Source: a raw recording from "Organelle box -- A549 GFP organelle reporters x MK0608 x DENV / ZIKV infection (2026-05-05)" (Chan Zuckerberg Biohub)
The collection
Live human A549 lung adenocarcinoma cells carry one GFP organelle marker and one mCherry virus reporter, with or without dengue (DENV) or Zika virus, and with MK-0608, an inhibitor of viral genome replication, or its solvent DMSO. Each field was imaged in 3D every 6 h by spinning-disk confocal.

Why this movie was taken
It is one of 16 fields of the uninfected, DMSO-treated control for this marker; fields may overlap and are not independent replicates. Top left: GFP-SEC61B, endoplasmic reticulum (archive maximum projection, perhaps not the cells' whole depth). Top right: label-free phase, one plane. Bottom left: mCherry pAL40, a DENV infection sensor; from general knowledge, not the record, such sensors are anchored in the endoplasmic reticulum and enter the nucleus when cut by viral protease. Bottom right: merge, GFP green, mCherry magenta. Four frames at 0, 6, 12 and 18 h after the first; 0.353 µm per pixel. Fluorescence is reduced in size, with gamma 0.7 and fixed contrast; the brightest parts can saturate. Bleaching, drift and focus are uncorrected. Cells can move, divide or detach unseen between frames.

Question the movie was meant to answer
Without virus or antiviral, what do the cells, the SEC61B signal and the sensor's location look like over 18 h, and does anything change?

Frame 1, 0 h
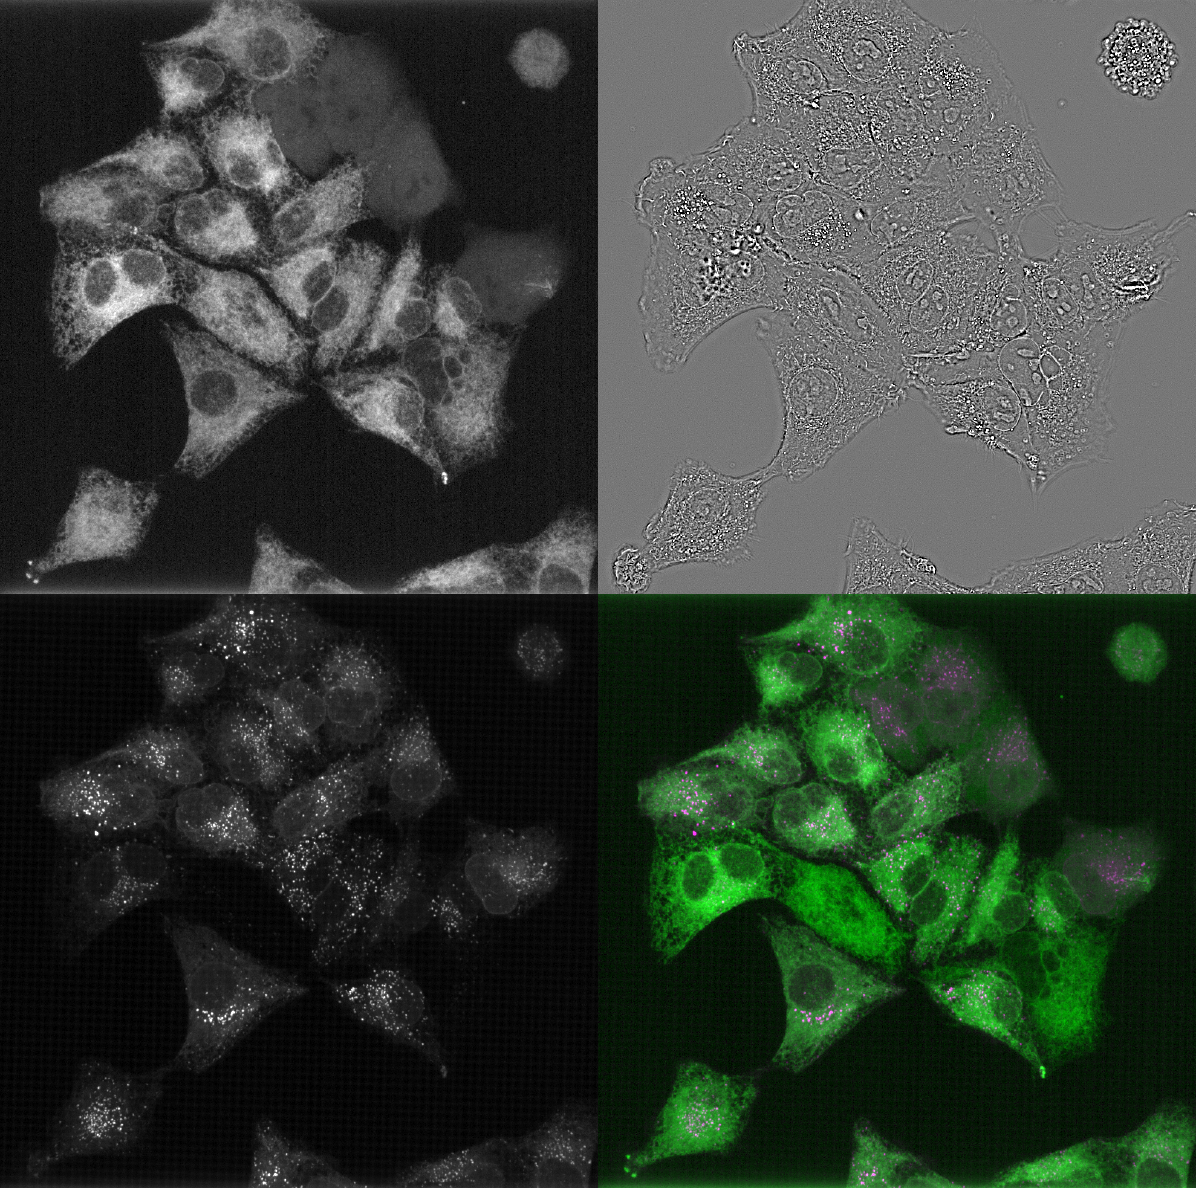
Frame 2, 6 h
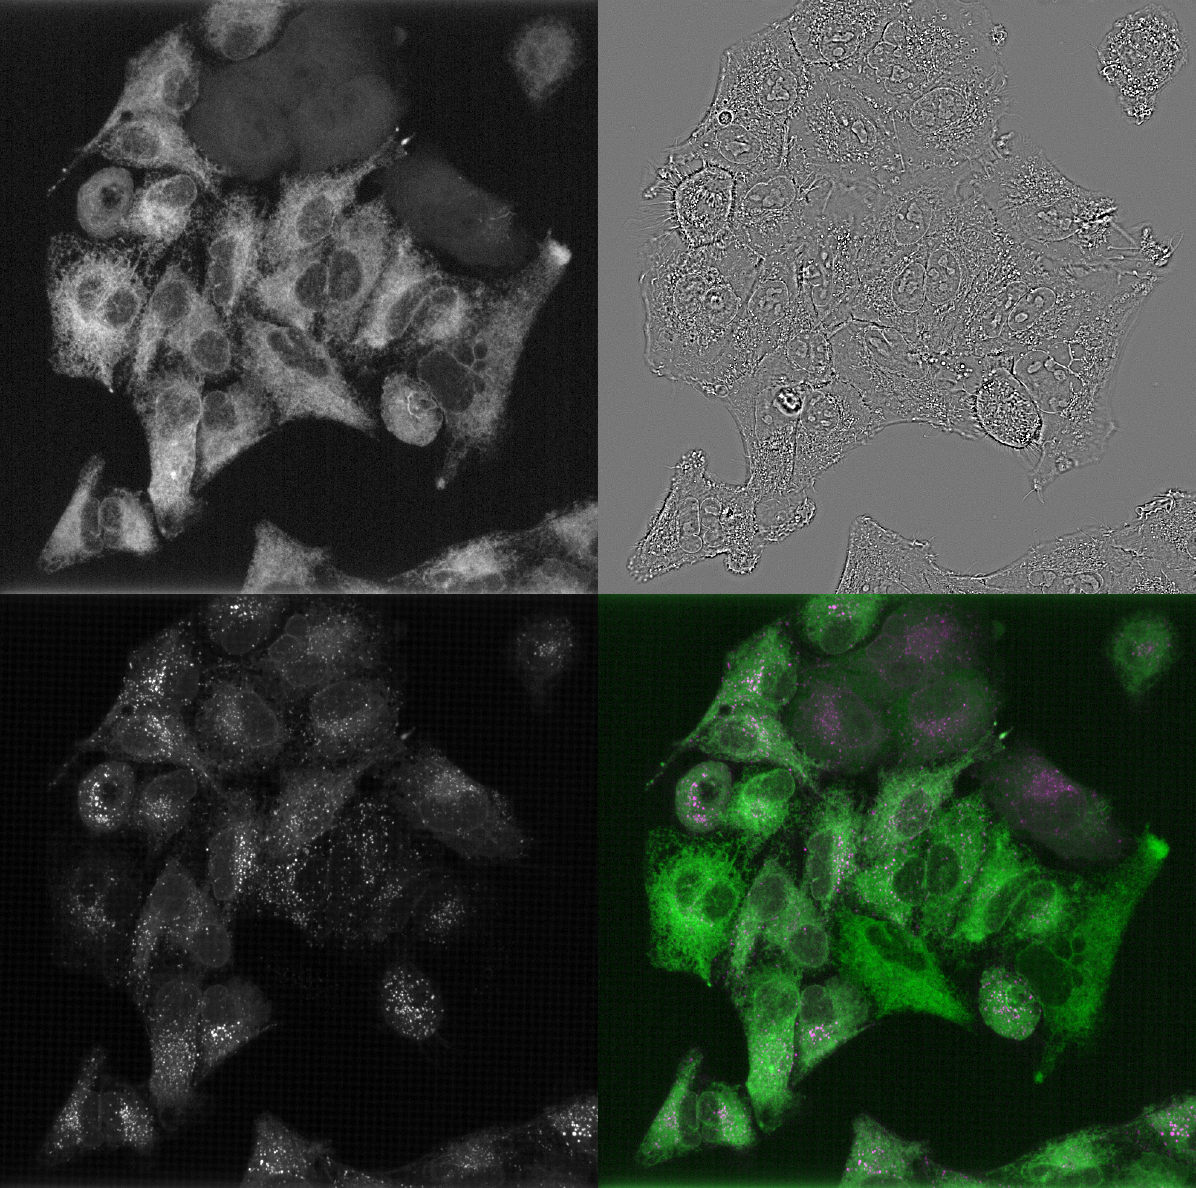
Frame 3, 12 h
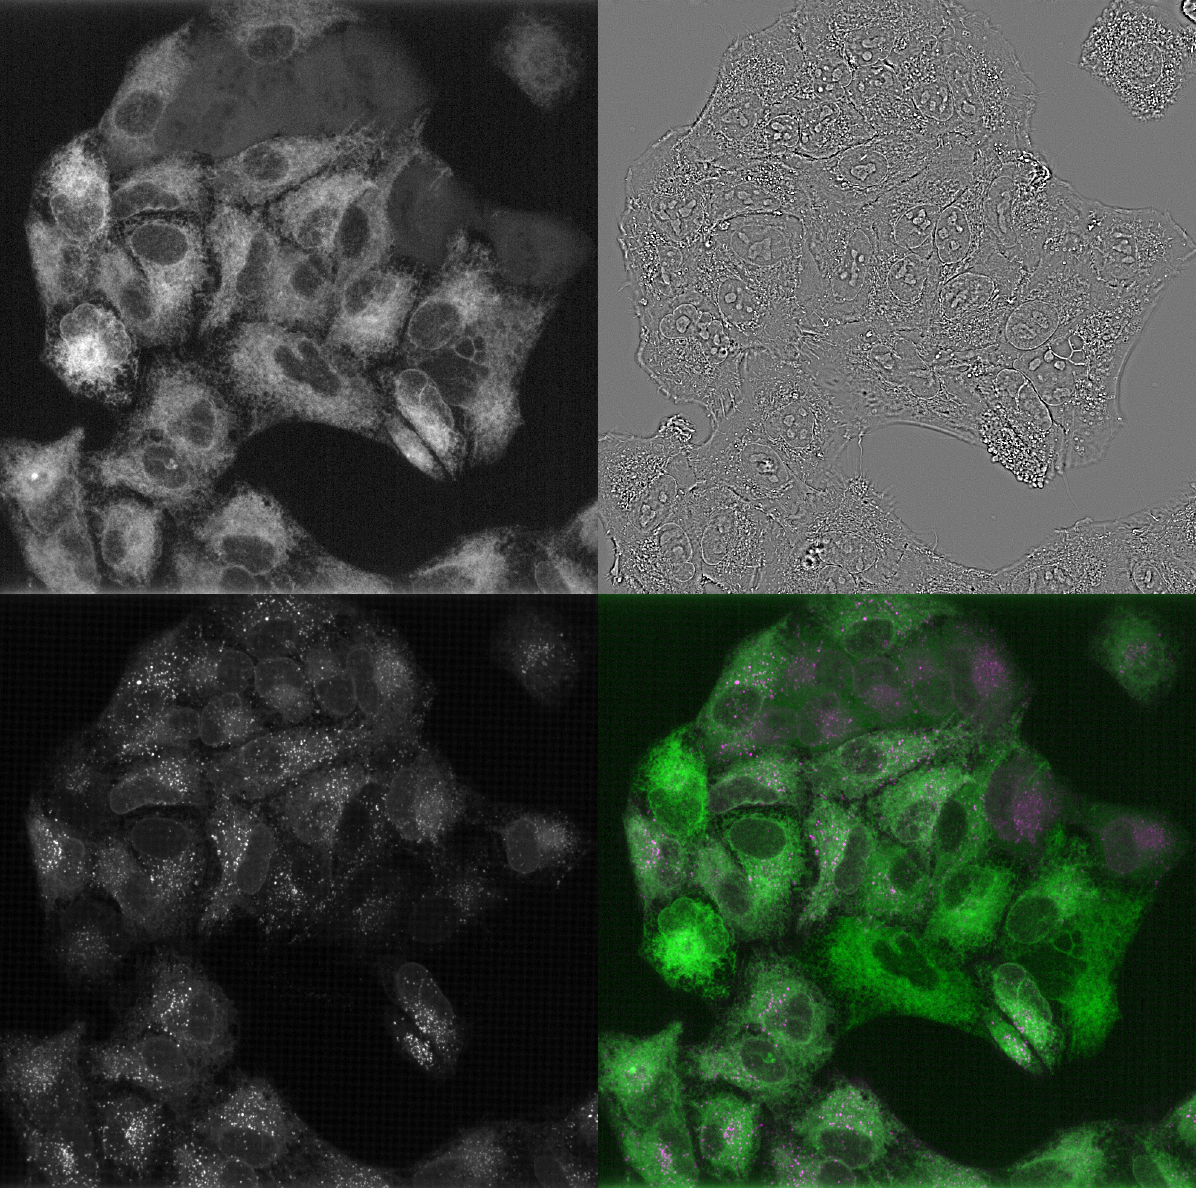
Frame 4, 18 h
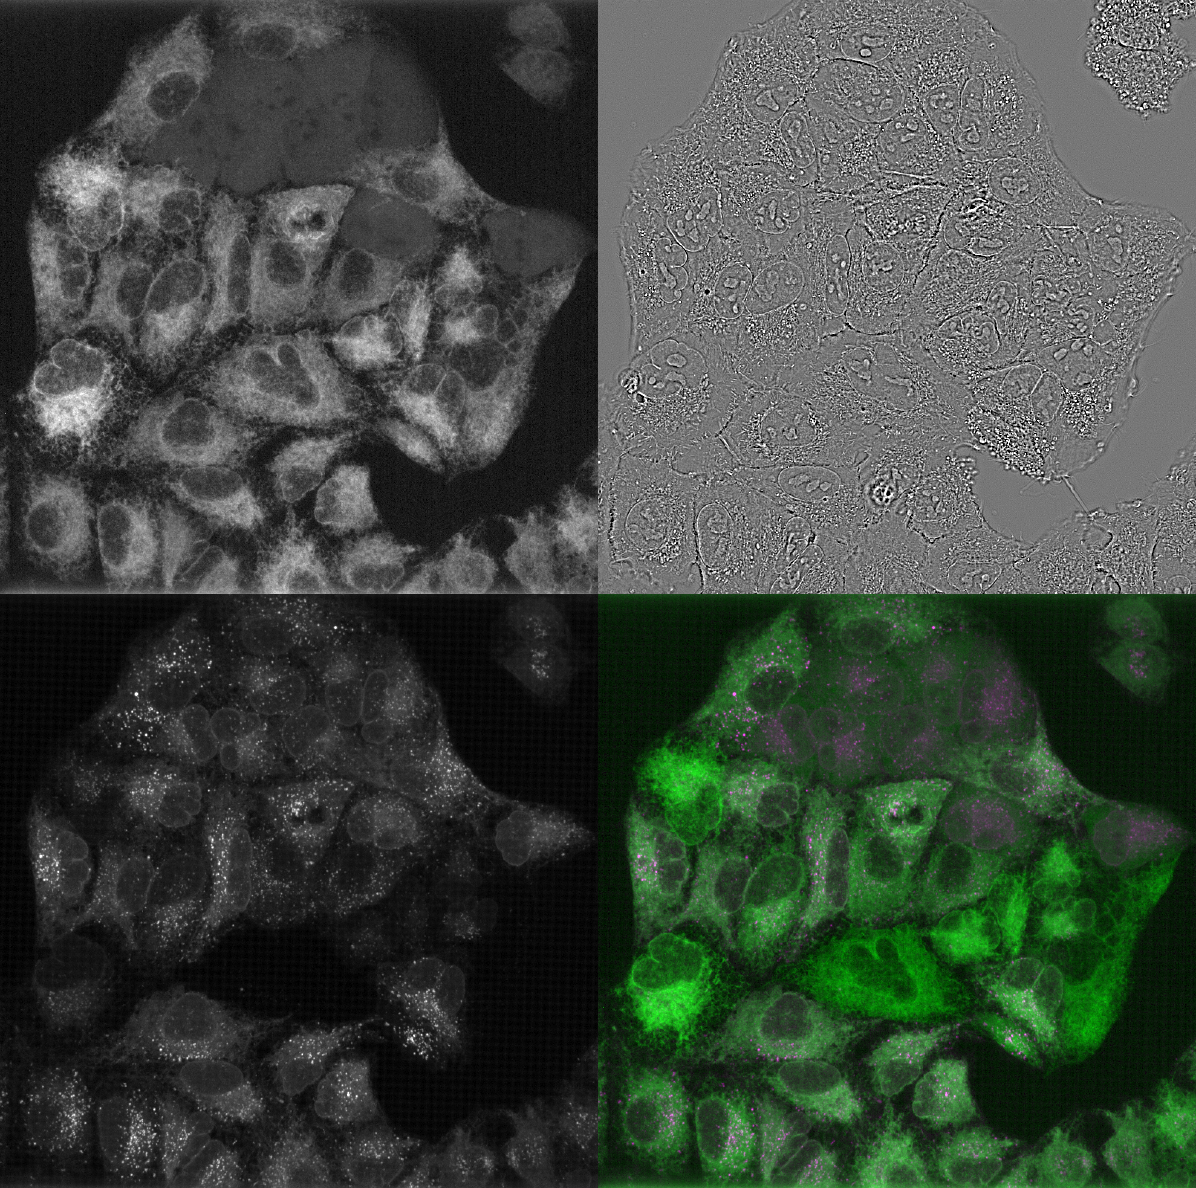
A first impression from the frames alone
The most abnormal nuclei occur mainly in cells that have little virus sensor and strong SEC61B. The frames show that the two-nucleus, multi-nucleus and cleft-nucleus cells all have strong SEC61B and little sensor. The strong-SEC61B cells that later flank the two-nucleus cell's site, at least one with a large lobed nucleus, are also sensor-poor. The notes describe uneven expression and abnormal nuclei separately but do not connect them. It is known that missegregation can delete or duplicate a transgene and that tetraploid cells change expression. My inference is that one unstable subclone lost or silenced the sensor, or that extra genome copies raised SEC61B in cells that already lacked it. If so, sensor-negative cells would be a biased, partly polyploid subset in infection experiments. The sample is a handful of possibly related cells, and some sensor-poor cells have ordinary nuclei.

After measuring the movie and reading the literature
Odd nuclei and missing sensor: probably coincidence
In one field a few cells with odd-shaped or extra nuclei carry little or none of the red virus sensor, but across 155 cells in five other fields such cells carried no less sensor than ordinary ones, so a general link is not supported, while a link limited to the very few sensor-free cells remains untested.

The tests that would settle this could not be run: DNA content, transgene copy number, and scoring of all control fields by an independent, fully blind reader. What could be run is a count in six movies.

Every cell should carry green SEC61B and a red ER-anchored dengue sensor. The first reader noticed that the oddest nuclei sat in cells lacking red and rich in green.

In the main field this is partly so. The cleft cell and the multi-nucleus cell have sensor at empty-background level in 4 of 4 frames, against 75-95 in ordinary neighbours. The two-nucleus cell and the lobed pair later at its site are low (43-66), not empty. Strong SEC61B holds for 3 of these 5 cells; the two null cells rank mid-field or below. The lobed pair may descend from the two-nucleus cell, but no division was filmed, so five cells may be three lineages. At 18 h, 3 of 8 abnormal cells are sensor-rich, and the association is not significant (p=0.35; 0.065 when divided by SEC61B). At 0 h it is (p=0.025), in the cells that prompted the claim.

In five other fields I scored 155 cells on green, in a frame whose red I had not viewed. The 43 with abnormal nuclei carried more sensor than the rest (AUC 0.65, p=0.003), chiefly in the DMSO well; divided by SEC61B, there is no difference. A planted 30% deficit was detectable. So abnormal cells in general are not sensor-poor.

Sensor-null cells are a weaker test. Of 11 elsewhere, 9 had ordinary nuclei and none was clearly abnormal, but 7 of the 11 come from the MK-0608 well, some are neighbours, one is doubtful, and power is only 0.27 against a true 50% abnormal. In the DMSO well including the main field, 3 of 7 very-low-sensor cells are clearly abnormal against 13 of 97 (p=0.07). That counts against me; two of the three are the original cells.

The maximum projection can make overlapping cells look multi-nucleate, here and in my counts. It does not explain persistent red-null cells with bright green beside bright-red neighbours. Saturation and bleed-through are too small to matter.

I conclude that patchy reporter expression and common misshapen nuclei probably coincide here. Missegregation, silencing and shared ancestry are untested. Silencing of chromosomes from micronuclei is known (PMC10322708), and nothing here adds to it. The record has no paper and does not mention the matter. A practical note remains: a few cells emit no sensor signal, and so could not report infection.

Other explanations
1. Local lineage effect: one sensor-poor, unstable family. For: sensor-poor cells are near one another and the lobed pair appears at the two-nucleus cell's site with similar sensor (43-66 v 43-45). Against: two distinct sensor levels (background v about 40-65), about two-fold SEC61B difference, sensor-rich neighbours also lobed. Untestable without tracked divisions or genotyping. About 0.15.
2. Causal link (missegregation deletes or silences the sensor, or extra genomes raise SEC61B). For: possible in principle (PMC10322708, PMC3671967); DMSO-well null cells, p=0.07. SEC61B is in fact higher in abnormal cells of the other fields (AUC 0.70, p<0.001), which the extra-genome idea predicts; but sensor rises with it, so thickness or overall expression is as good. Against: no sensor deficit in abnormal cells generally; the two null cells are not SEC61B-high. About 0.07.
3. Optics and processing. Overlapping cells in the SEC61B maximum projection can mimic double, multiple or lobed nuclei; the persistent cleft and multi-nucleus shapes over 12-18 h argue against this for those two, but it could mislabel cells elsewhere and dilute a link. Projection depth or focus could alter intensities, and how the mCherry panel was projected is not stated; but both null cells stay at background in 4 of 4 frames beside bright neighbours. Bleed-through is small (bright GFP, background mCherry). Saturation <0.04% of mCherry pixels. Gamma was inverted. About 0.03.
4. Reading bias: nuclei show in SEC61B-positive cells and not in the SEC61B-poor, sensor-rich patch, where lobed nuclei are visible only in mCherry (picture, not counted). Contributes to the main explanation.

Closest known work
Nearest, PMC10322708 (opened): chromosomes from micronuclei lose transcription, sometimes heritably (12 of 44 re-incorporated chromosomes defective); a U2OS reporter behaved likewise. Same: nuclear abnormality with reporter silencing. Differs: induced micronuclei and a followed chromosome; here no locus is followed and no population link was found. Nothing is left as new.
PMC3671967 (opened): loss of an EGFP-bearing artificial chromosome reports missegregation in HT1080. Differs: artificial chromosome, not this sensor.
PMC6199859 (opened): staurosporine makes polynucleate A549 cells, not seen as a significant fraction in untreated cultures. Same line; differs: drug, no reporter comparison.
PMC9640912 (opened): ER-anchored DENV protease reporter in U2OS; the passages read do not relate reporter level to nuclear shape.
PMC8371933, PMC5923373, PMC4924756: not opened, search openings only.

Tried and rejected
Automatic nuclear areas as a ploidy proxy: contours leaked, not used. Null thresholds 12, 20 and 40 and the bottom quartile: no enrichment in the other fields. Mean mCherry including puncta: other fields AUC 0.61, p=0.038, abnormal higher; main 0.25 (p=0.17) and 0.34 (p=0.24). Not possible: DNA content, copy number, an independent scorer, tracked divisions, the other control fields (five-movie limit).

